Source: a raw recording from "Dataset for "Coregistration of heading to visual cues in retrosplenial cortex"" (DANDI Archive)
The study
The authors image calcium activity in posterior dysgranular retrosplenial cortex of awake, head-fixed mice inside a round, air-floated chamber with visual cues on its wall, to ask how this cortex relates the sense of heading to visual landmarks. Across the collection the chamber is turned by a motor or by the mouse, or the mouse itself is turned; local excitatory neurons or incoming axons are imaged.

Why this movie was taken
It is one of many recordings, not chosen for what it shows. A motor turns wall and floor around female mouse SKKS091 (Slc17a7-Cre; TITL-GCaMP6s); the wall pattern of stars and bars repeats every 180 degrees. This is the first rotation block, lit according to the protocol. One two-photon fluorescence panel: excitatory neurons express GCaMP6s, brighter when calcium rises with firing. 150 frames, 0 to 59.6 s, about 0.4 s apart (four raw frames averaged; the file's own rate would halve these times). Pixels 1.09 µm, field about 520 µm. Heading starts at 201 degrees and changes about 20 degrees/s, unevenly near 17 to 20 s; full turns end at 17.6, 36.2 and 54.3 s. Cue positions are not recorded. Sideways motion is corrected; focus shifts and bleaching are not. Contrast is fixed.

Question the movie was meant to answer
Does the fluorescence of individual neurons change as the chamber turns, and does any change relate to heading or to the repeating wall pattern?

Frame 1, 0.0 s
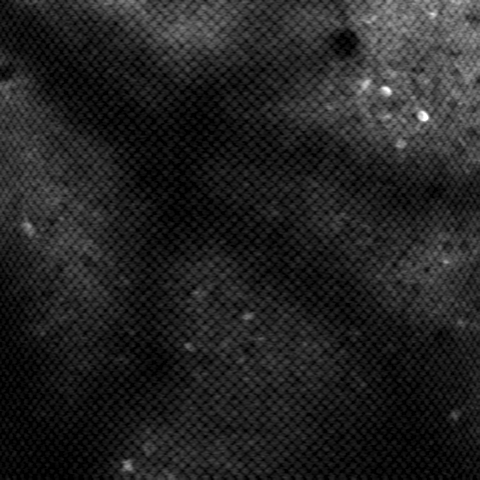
Excitatory neurons of dysgranular retrosplenial cortex sit where visual input meets the head-direction signal, known from other work to reach this cortex from the anterior thalamus. A neuron that fires takes in calcium, which GCaMP6s reports as a rise over a few hundred milliseconds and a fall over a second or more, so brief firing will look smeared across several frames. Turning wall and floor around a still head moves the landmarks without the matching vestibular signal. A cell tied to one heading should brighten once per turn, about every 18 s; a cell tied to the repeating pattern, twice.

At the start, only a few cell bodies stand out. Two compact somata, roughly 13 µm across, are much brighter than the rest, with dimmer neighbours in the same patch of bright neuropil and a few faint cells scattered elsewhere. The broad dark bands are probably shadows of surface vessels absorbing light, and the round dark spot beside the bright patch is probably a vessel diving into the cortex, so cells in dark regions may be hidden rather than silent. One frame cannot separate firing from high resting calcium or heavy indicator expression; the coming fluctuations must decide. The fine crosshatch is instrumental, not tissue structure.

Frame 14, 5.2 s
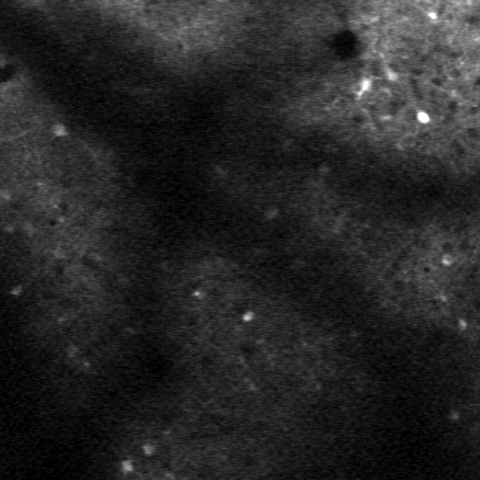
Single neurons are firing at different moments, so the brightness of the first two somata was not simply fixed heavy expression. Below the diving vessel, one of the pair loses its calcium signal steadily and is a faint ring in the neuropil by 3.2 s, having lost about half of it by 2.0 s, a pace that fits GCaMP6s decay after firing. Its neighbour with a short process, probably a dendrite, brightens over the same seconds and peaks near 2.8 s. The other original bright cell dips, then climbs to its brightest by 5.2 s. In the central patch, another soma flares by 0.8 s and declines only partly. These staggered, opposite changes point to separate calcium transients.

The chamber has turned only about 100 degrees, less than one pattern repeat, so tuning cannot be judged; the cell bright at both ends does not yet suggest a single narrow heading preference. Several faint somata, and one with a process near the vessel, appear together at 5.2 s as the crosshatch weakens and neuropil sharpens, so tissue movement or a focus shift may have revealed them rather than firing.

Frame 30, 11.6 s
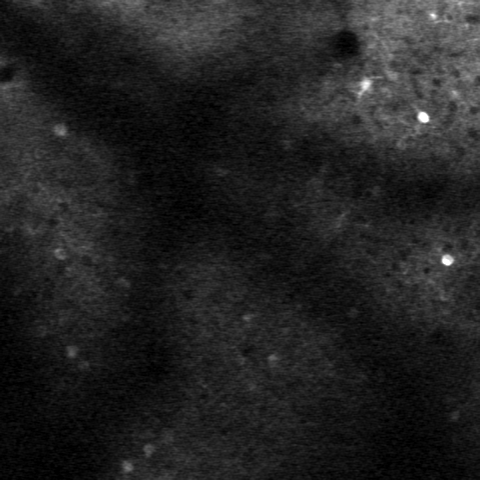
Different excitatory neurons are taking turns firing as the chamber moves through the second part of its first turn. The cell across the dark band, in the patch farthest from the vessel on the same side, is the clearest: fairly dim, with a dark nucleus because GCaMP6s fills mainly cytoplasm, until 8.0 s. It then brightens steeply within 0.4 s, at 8.4 s, and stays high to 10.8 s, only beginning to fall by 11.6 s, so it is probably firing repeatedly rather than once. Another central soma peaks briefly at 10.4 s while the central soma that was bright earlier goes quiet.

Near the vessel, two somata with processes are brightest at 6.0 s. One fades over about 4 s, as GCaMP6s would after firing, while the other dips to 9.6 s and recovers by 10.8 s. The ring-shaped cell below the brightest soma and the neuron that was bright at the start also brighten modestly at 6.0 to 6.4 s. So many cells rising together could mean shared firing or sharper focus, and their later separate fading favours some firing.

The chamber has passed one pattern repeat, near 9 s. The brightest cell stays elevated throughout, arguing against narrow tuning; other cells need a second pass.

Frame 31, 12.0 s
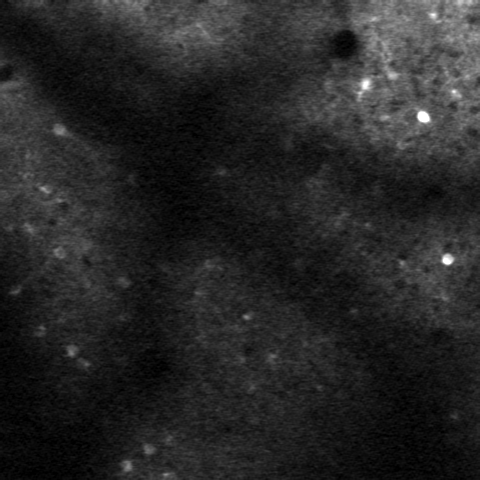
Many neurons and processes brighten together here, and movement of the cortex in depth is the likelier cause, although shared firing cannot be excluded. In one 0.4 s step, many faint somata and short processes appear together on the side away from the diving vessel and around it, while a thin process in the dim region between the bright patches fades. The process-bearing neuron below the vessel loses one dendrite-like process but keeps a bright soma and another process. GCaMP6s normally decays too slowly for calcium decline alone to erase processes this fast. Thin processes are also the structures most easily lost in a small depth shift, whereas somata about 10 µm wide change brightness relatively little over a few microns (PMC7318612). Against a large shift, the dark, probably nuclear, spots near the vessel keep their pattern, and the neuropil brightens too, which either cause could produce. The mouse shifting its body is a plausible source of movement, but the frames cannot show it.

The two brightest somata stay bright, consistent with continued high calcium. The chamber turned only about 8 degrees, so this adds nothing on tuning.

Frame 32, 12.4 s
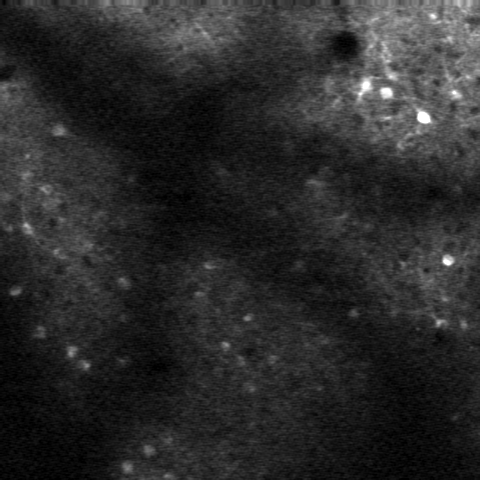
One neuron has very probably begun to fire while the cortex is also moving. Below the diving vessel, between the process-bearing neuron and the brightest cell, the soma that was bright at the start and then faded to a faint ring lights up in 0.4 s. A strong burst could raise GCaMP6s that fast, and its two neighbouring somata change little, which favours firing by this one cell. Fine processes sharpen around the same cells, including one apparently joining the brightest soma and a curved one below it. In the patch across the dark band a process emerges beside a soma, and small somata appear there and elsewhere. So many structures appearing at once suggest a changed focal plane rather than coordinated firing. The pattern of dark spots near the vessel also changes slightly more here than in the steps around it, and a filled strip about 3 to 4 µm wide at the frame edge shows that a sideways shift was corrected.

A slow decline in the relit soma would support a calcium transient; abrupt loss alongside the processes would point to movement. Another 8 degrees or so of rotation cannot test tuning.

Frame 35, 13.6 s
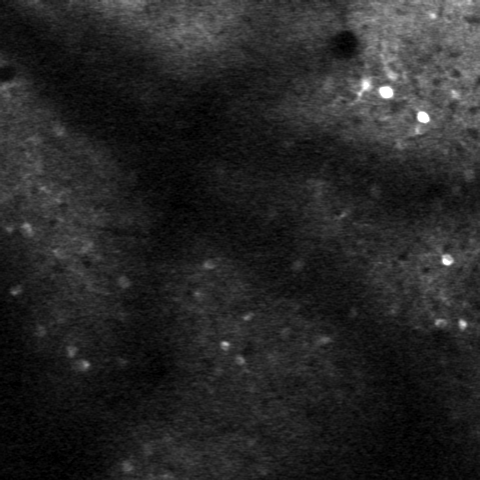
The neuron below the diving vessel that lit up at 12.4 s has very probably fired a burst. Its soma brightens further by 12.8 s to the limit of the display and stays there through 13.6 s, while the process between it and the brightest soma, clearest at 12.8 to 13.2 s, is lost and the curved one fades to a stub by 13.6 s. A soma that persists while nearby dendrites slip away fits calcium held in the cell better than a brief tilt of the plane. Clipping hides whether its calcium is still rising.

In the patch across the dark band, a small soma at the lower edge also brightens by 12.8 s, peaks near 13.2 s and is still bright, while its neighbour changes from a bright spot with a process to a dim ring, probably because the plane now cuts through its nucleus. Depth is therefore still changing, and the fading of several faint cells elsewhere cannot be read as silence.

The chamber turned only about 24 degrees; if this burst reflects heading, it should recur one turn later, near 31 s, and if it reflects the pattern, also half a turn later.

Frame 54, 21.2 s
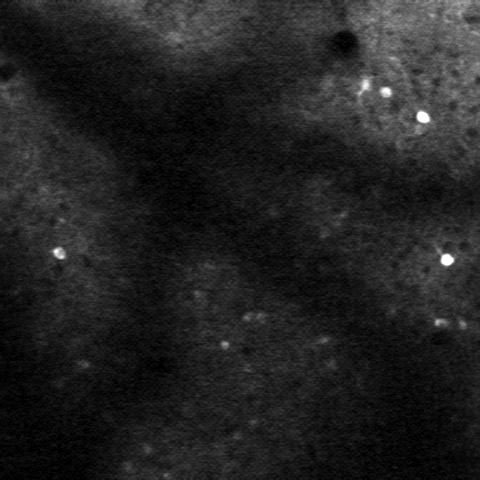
Excitatory neurons keep joining and rejoining one at a time, and their calcium outlasts a single brief burst. The neuron below the diving vessel stays at the display limit from 13.6 to 20.0 s, then dims clearly by 21.2 s, which supports the earlier burst reading. Saturation lasting this long probably means it kept firing, although clipping hides when its decline began. Its brightest neighbour remains saturated, while the dendrite-like process below that cell sharpens and fades, so depth is still drifting slightly.

Across the field, a soma only faintly visible at 16.0 s is a bright ring by 17.6 s, peaks near 20.0 s and declines. Across the dark band, the soma that fired at 8.4 s has dimmed to a ring, then jumps to saturation at 20.4 s. A process appears beside it, so movement may contribute, but other cells dim at the same time. Its two rises come about two-thirds of a turn apart, matching neither one turn nor one pattern repeat.

The first turn ended at 17.6 s, but the second has only begun, and its uneven start could itself drive firing. Neither heading nor pattern tuning is established.

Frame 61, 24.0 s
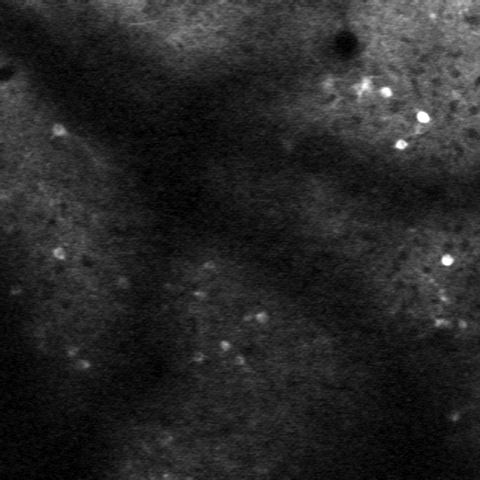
A further neuron has very probably fired: the soma below the brightest cell is lost in the neuropil at 22.4 s, lights up within 0.4 s, at 22.8 s, around a darker nucleus, and remains bright at 24.0 s. The process between the two cells reaches toward it by 23.6 s, so it may belong to this neuron rather than its saturated neighbour. Across the dark band, the soma that jumped at 20.4 s stays near the display limit after its process disappears, which favours firing there.

Calcium in the ring-shaped cell across the field falls gradually, as expected after firing, while another soma near the same edge brightens from 23.6 s. A central cell also rises, but small neighbours appear as neuropil sharpens, so depth may contribute.

The neuron that burst at 12.4 s dims to 22.8 s, then partly recovers, without a clear repeat half a turn later; its long saturation makes this a weak test. Faint cells near the vessel also appeared about one turn ago, but movement was suspected then too.

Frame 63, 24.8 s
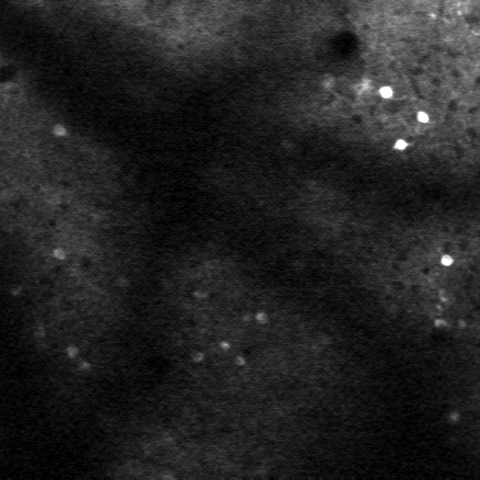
Two neighbouring excitatory neurons have probably fired again, raising calcium within about 0.4 s. Below the diving vessel, the neuron that burst at 12.4 s goes from partly recovered at 24.0 s to the display limit by 24.4 s and stays there. The newly recruited cell below the brightest soma also saturates, and its darker nucleus is no longer distinguishable, either because cytoplasmic GCaMP6s signal swamps it or because the plane has moved off it. Two cells rising in one step invites a depth explanation, but the process-bearing neuron beside the first cell has dimmed by 24.8 s and nearby fine processes soften, so sharper focus does not explain the gain.

The first neuron's second rise comes roughly two-thirds of a turn after its first, matching neither one turn nor one pattern repeat. That weakens simple pattern locking; heading awaits the predicted return near 31 s. Opposite small changes in a faint pair across the field may reflect depth.

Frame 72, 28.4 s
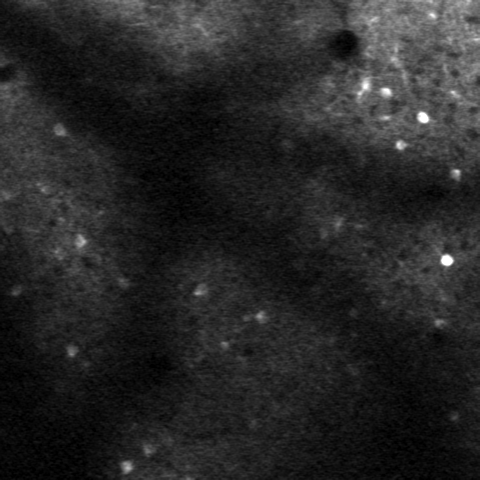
Two neurons that fired together near 24.4 s are now clearing their calcium while others are recruited. The cell below the brightest soma dims from about 26.4 s, and its darker nucleus is visible again by 28.0 s, favouring the earlier idea that strong cytoplasmic signal had hidden it. The neuron that burst at 12.4 s falls more slowly, leaving saturation only by 28.0 s. Their brightest neighbour stays high, so the fall is specific to those cells.

In the dark band beyond them, a soma appears at 26.4 s and steps up again by 28.4 s, probably through firing. Across the band, the soma that was saturated dips to 27.2 s and returns to the limit in one step at 27.6 s, suggesting renewed firing. This comes about one turn after its first rise at 8.4 s, near headings of 30 and 7 degrees, but the rise at 20.4 s lies between them. Two somata far from the vessel also emerge from 26.4 s, and one across the field brightens by 28.4 s, but dendrites sharpening near the vessel by 28.0 s mean depth changed too, so these are less certain.

Of the two process-bearing neurons bright near 6 s, one was still fairly bright a turn later, then dipped between 24.8 and 26.4 s, and the other did not return, giving no clear heading repeat.

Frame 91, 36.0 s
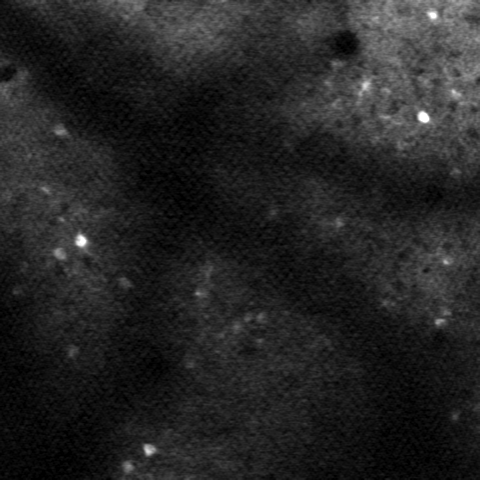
Activity has passed to a different set of excitatory neurons, and the first heading prediction is not met by a burst. The neuron that burst at 12.4 s should have risen strongly again near 31 s. It instead dims to 30.4 s, recovers modestly to 31.6 s while the rest of the picture also brightens, then almost merges with neuropil by 36.0 s. Focus could explain that small rise, so it is weak evidence either way. Its neighbour below the brightest soma and the cell in the dark band also fade, over several seconds. Across that band, the bright soma loses most of its calcium between 32.0 and 34.8 s, after roughly 12 s of high signal. The brightest soma stays saturated, so general dimming or bleaching cannot explain these losses.

Across the field, one soma rises again in a step at 30.8 s, reaches its highest signal near 31.2 s and stays high, probably through sustained firing. Its neighbour, the ring-shaped cell that peaked near 20 s, rises later, peaks near 34.2 s, then falls. A soma beyond the vessel brightens by 30.8 to 32.0 s. The small central cells and dendrites that come and go near 32.0 s probably reflect depth.

With the second turn nearly complete, no followed neuron shows a clear once- or twice-per-turn rhythm.

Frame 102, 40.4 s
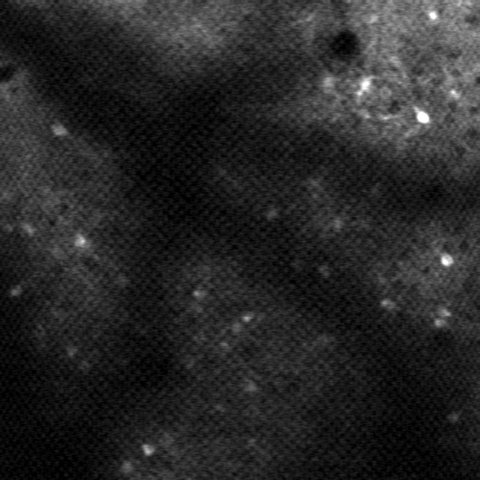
An excitatory neuron across the dark band has regained high calcium. This soma reached its dimmest near 38.8 s and brightens steeply from neuropil level at 40.0 s to the display limit by 40.8 s, so it has very probably fired again. Its last low-to-high jump, at 20.4 s, was also early in a turn, but the two headings differ by about 35 degrees. At either heading in the first turn, between about 2.4 and 4.2 s, it was dim. It also rose at 8.4 s and 27.6 s, at quite different headings. Its calcium rises therefore do not support one preferred heading. Dendrites sharpen below the vessel in the same step, and one appears on the still-saturated brightest soma, so depth may contribute, as at 20.4 s. A slow decline would favour firing, and a response tied to this heading would predict another rise near 58 s.

Across the field, the soma high since 30.8 s holds until about 39.2 s, then dims, and its neighbour has nearly vanished. Their losses precede the final focus change, fitting reduced firing, though depth may exaggerate the end. Several small central somata appear together by 36.8 s, more likely from depth.

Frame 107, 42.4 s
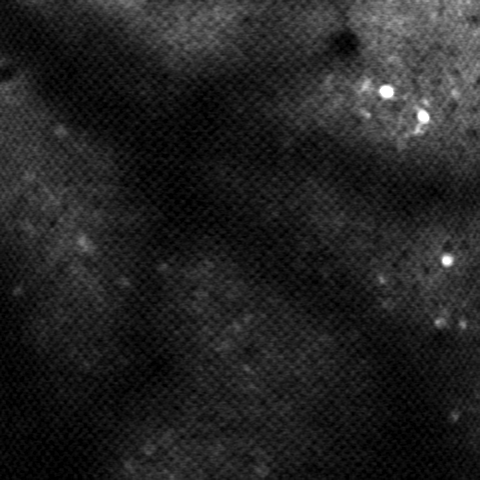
The neuron below the diving vessel that burst at 12.4 s and again near 24.4 s has almost certainly fired another burst. At 40.4 s it is a faint ring, and its cytoplasm brightens around a darker nucleus through 41.6 s. It then reaches the display limit at 42.0 s, within 0.4 s, and stays there. The process-bearing neuron beside it dims and small somata elsewhere fade, so sharper focus does not explain this gain.

This rise follows the second by 17.6 s, close to one turn, and falls at a similar heading, about 320 degrees, one-third through the cycle. In the first turn the same heading came near 6 s, when the neuron brightened only modestly along with many others. The 12.4 s burst came two-thirds through its turn and had no strong repeat near 31 s, so heading tuning remains only a hint. Pattern tuning would predict another rise near 51 s; the next heading repeat would fall about where the movie ends.

Across the dark band, the soma that brightened by 40.4 s stays near the display limit while fine processes come and go, favouring firing there. Scattered fading probably reflects drifting depth.

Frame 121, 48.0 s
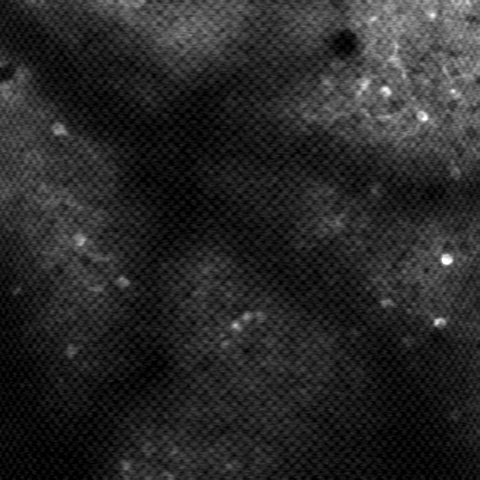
Two neighbouring excitatory neurons dim together, including the brightest soma, which had stayed high for more than two turns, but movement of the cortex probably explains much of this. Below the diving vessel, the neuron that fired near 42 s stays near the display limit until about 45.6 s, then fades to 47.6 s and brightens partly at 48.0 s. The brightest soma shrinks slightly by 44.4 s, loses most of its signal between 46.0 and 47.6 s, becomes a dim ring and also recovers partly at 48.0 s. Residual sideways shifts of about 2 µm remain between 45.2 and 46.8 s, and the ring shows that the plane still cuts this cell, probably through its nucleus. Some reduction in firing remains possible. No such loss was seen at this point in earlier turns, so it does not look tied to heading.

Across the dark band, the bright soma dips to 45.2 s and rebounds by 46.0 s while these cells fade, possibly through renewed firing. This rise comes near the heading of its rises at 8.4 and 27.6 s, but its jumps at 20.4 and 40.4 s do not, so a heading preference is still unclear. The small central somata return from about 44.8 s, and dendrites sharpen around the vessel by 48.0 s, so the plane is again shifting and their reappearance is weak evidence of firing.

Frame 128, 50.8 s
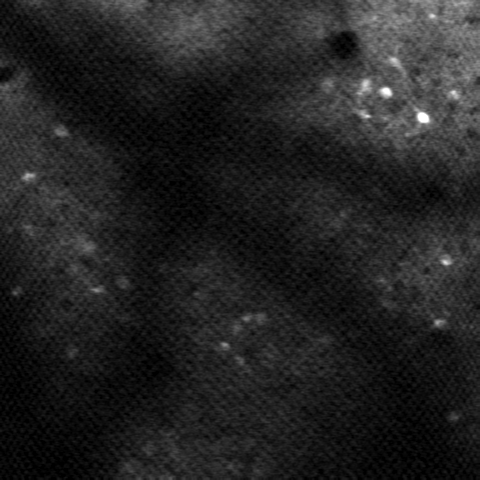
The brightest soma has probably resumed strong firing, although depth movement exaggerates its recovery. In one step after 48.0 s its dim ring fills in as dendrites sharpen around it, so the plane probably moved off the nucleus. The soma then dips, reaches saturation by 50.0 s and stays bright at 50.8 s while nearby processes soften, which favours a real calcium rise. The process-bearing neuron brightens at 48.4 s but fades by the end.

The neuron that burst at 42 s brightens at 50.0 to 50.4 s, about when pattern tuning predicted, and comes close to the display limit. The whole picture brightens in the same steps, and a similar rise occurred at 48.4 s, so this is only weak support.

Across the dark band, the bright soma dims gradually, fitting calcium clearance. Across the field, two faint somata flare in turn, probably after short bursts: one at 48.4 to 48.8 s, fading over the next 2 s, and another near 50.2 s, fading by 50.8 s. Their staggered timing is hard to explain by one focus change. The central cells trade brightness, more likely from depth.

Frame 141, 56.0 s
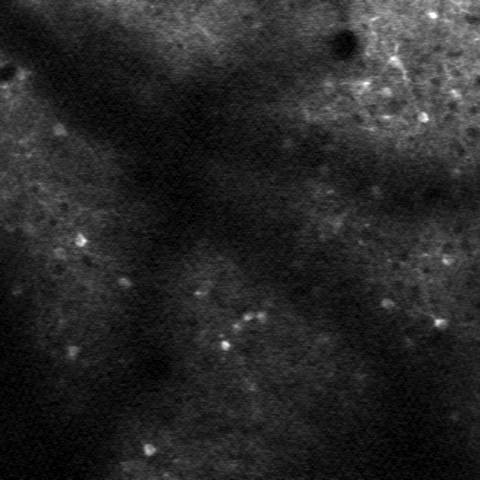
One soma across the dark band has probably fired again, but at yet another heading. It brightens strongly by 51.6 s, stays high to about 53.6 s, then declines. This rise comes about 11 s after the one near 40 s, so it fits neither one turn nor half a turn; another near 58 s would be less persuasive.

Below the diving vessel, the neuron that burst at 42 s dims by 52.4 s, recovers near the display limit at 53.2 to 53.6 s, then falls to a faint spot. This second peak is about as high as the one near 50.4 s and follows it by about 3 s, so it blurs any match to pattern timing. The rise comes as the frame brightens, so focus may contribute.

Two somata far from the vessel emerge by 53.6 s and are bright from 54.4 s, as is a central cell, probably partly through firing. Across the field, the soma that had been high from about 31 to 39 s also brightens from 52.8 s and is strong again by 56.0 s. Dendrites sharpen at 54.4 s, as the third turn ends, so depth probably contributes, including to the brightest soma's dimming by 55.2 s. The brief flares across the field are gone by 52.4 s.

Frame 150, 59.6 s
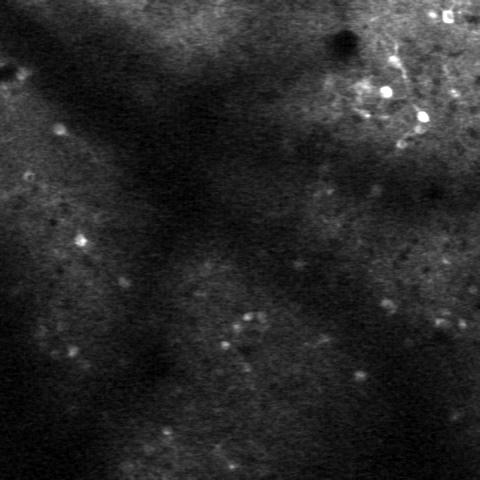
The neuron below the diving vessel has very probably fired again, close to the moment heading tuning predicted. Its soma is dim and rising slightly from 58.8 s, then reaches the display limit at 59.6 s, so a sharp calcium rise explains this better than a new plane. Its steep rises at 24.4, 42 and 59.6 s are each about one turn apart, at headings between 326 and 308 degrees. Against a clean preference, the same heading near 6 s in the first turn brought only a modest rise shared with other cells, and it was also high at 0.0, 12.4, 50.4 and 53.6 s.

Near the vessel, another soma becomes a bright ring around a dark nucleus from 58.8 s, probably through firing. A process below the brightest cell sharpens from 56.8 s, and the neighbour that fired near 24 s re-emerges at its end as a small ring, but faint somata also appear elsewhere, so depth contributes.

The soma across the dark band fades to neuropil level and shows no return near 58 s, so the heading at which it rose near 40 s is not reliably preferred. Individual neurons clearly change activity during rotation, but neither heading nor pattern tuning is established.

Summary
Excitatory neurons of dysgranular retrosplenial cortex can combine visual input with head-direction signals. GCaMP6s reports their firing as calcium rises that outlast the spikes. Here a few neurons took turns at high calcium. The neuron below the diving vessel was bright at 0.0 s and faded over about 3 s. It rose again at 12.4 s and stayed at the display limit to about 20 s, then rose steeply near 24.4, 42 and 59.6 s, with lower peaks at 48.4, 50.4 and 53.6 s. A neighbour below the brightest soma jumped at 22.8 s and then cleared. The brightest soma stayed high from about 5 to 46 s, dimmed partly through movement and recovered. Across the dark band, one soma rose at 8.4, 20.4, 27.6, 40.4, about 46 and 51.2 s. Many faint somata, dendrites and neuropil brightened together, most strongly from 11.6 to 12.4 s, probably because the tissue moved in depth, although shared activity cannot be excluded.

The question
The movie answers the question partly. Single neurons clearly changed fluorescence during rotation, in opposite directions and while nearby processes dimmed (24.0 to 24.8 s, 41.6 to 42.4 s). The neuron below the vessel is the best heading candidate: its rises at 24.4, 42 and 59.6 s fall at headings of 308 to 326 degrees. At that heading in the first turn, near 6 s, it brightened only modestly with many other cells, and it was also high at 0.0, 12.4 and 53.6 s. The soma across the dark band rose near headings of 7 to 36 degrees in three turns, but also near 140, 250 and 285 degrees. In another recording of the same field, also during rotation, the first neuron stayed at the display limit for most of one turn and the second stayed dim, so neither showed a fixed tuning. Three turns, slow indicator decay, clipping and depth shifts leave both tunings unproven. In another mouse whose recorded heading never changed, many somata fluctuated too, so fluctuation alone does not show that rotation is the cause.

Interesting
1. A few neurons held high calcium for many seconds, and the brightest soma did so for about two turns. This could be persistent firing, or high resting calcium in a heavily expressing cell. The sustained signal is fairly certain, its cause is not. Targeted electrical recording with a calcium-independent second label would separate these.

2. Two neighbours reached the display limit together near 24.4 s, but at a similar heading near 42 s only the neuron below the vessel did; at 59.6 s the other was a dim ring. Shared input may depend on behavioural state or chance as well as heading. Confidence is moderate, because depth could hide the neighbour. Volumetric imaging over many turns would test it.

3. Across about 60 traced somata, brightening steps grouped more strongly at half-turn spacing than at other spacings tested (mean vector length 0.33 against about 0.20 to 0.23 well away from it), and did so in the second recording of this field, but not with a constant heading. This could reflect the repeating pattern, yet neuropil brightened in step with the somata, a weaker half-turn grouping appeared in a recording whose wall is not described as repeating, and another with the repeating wall lacked a clear peak. Body movement or chamber mechanics locked to rotation could explain it. This is speculative; floor-motion and depth traces, with dark and non-repeating-wall controls, would test it.

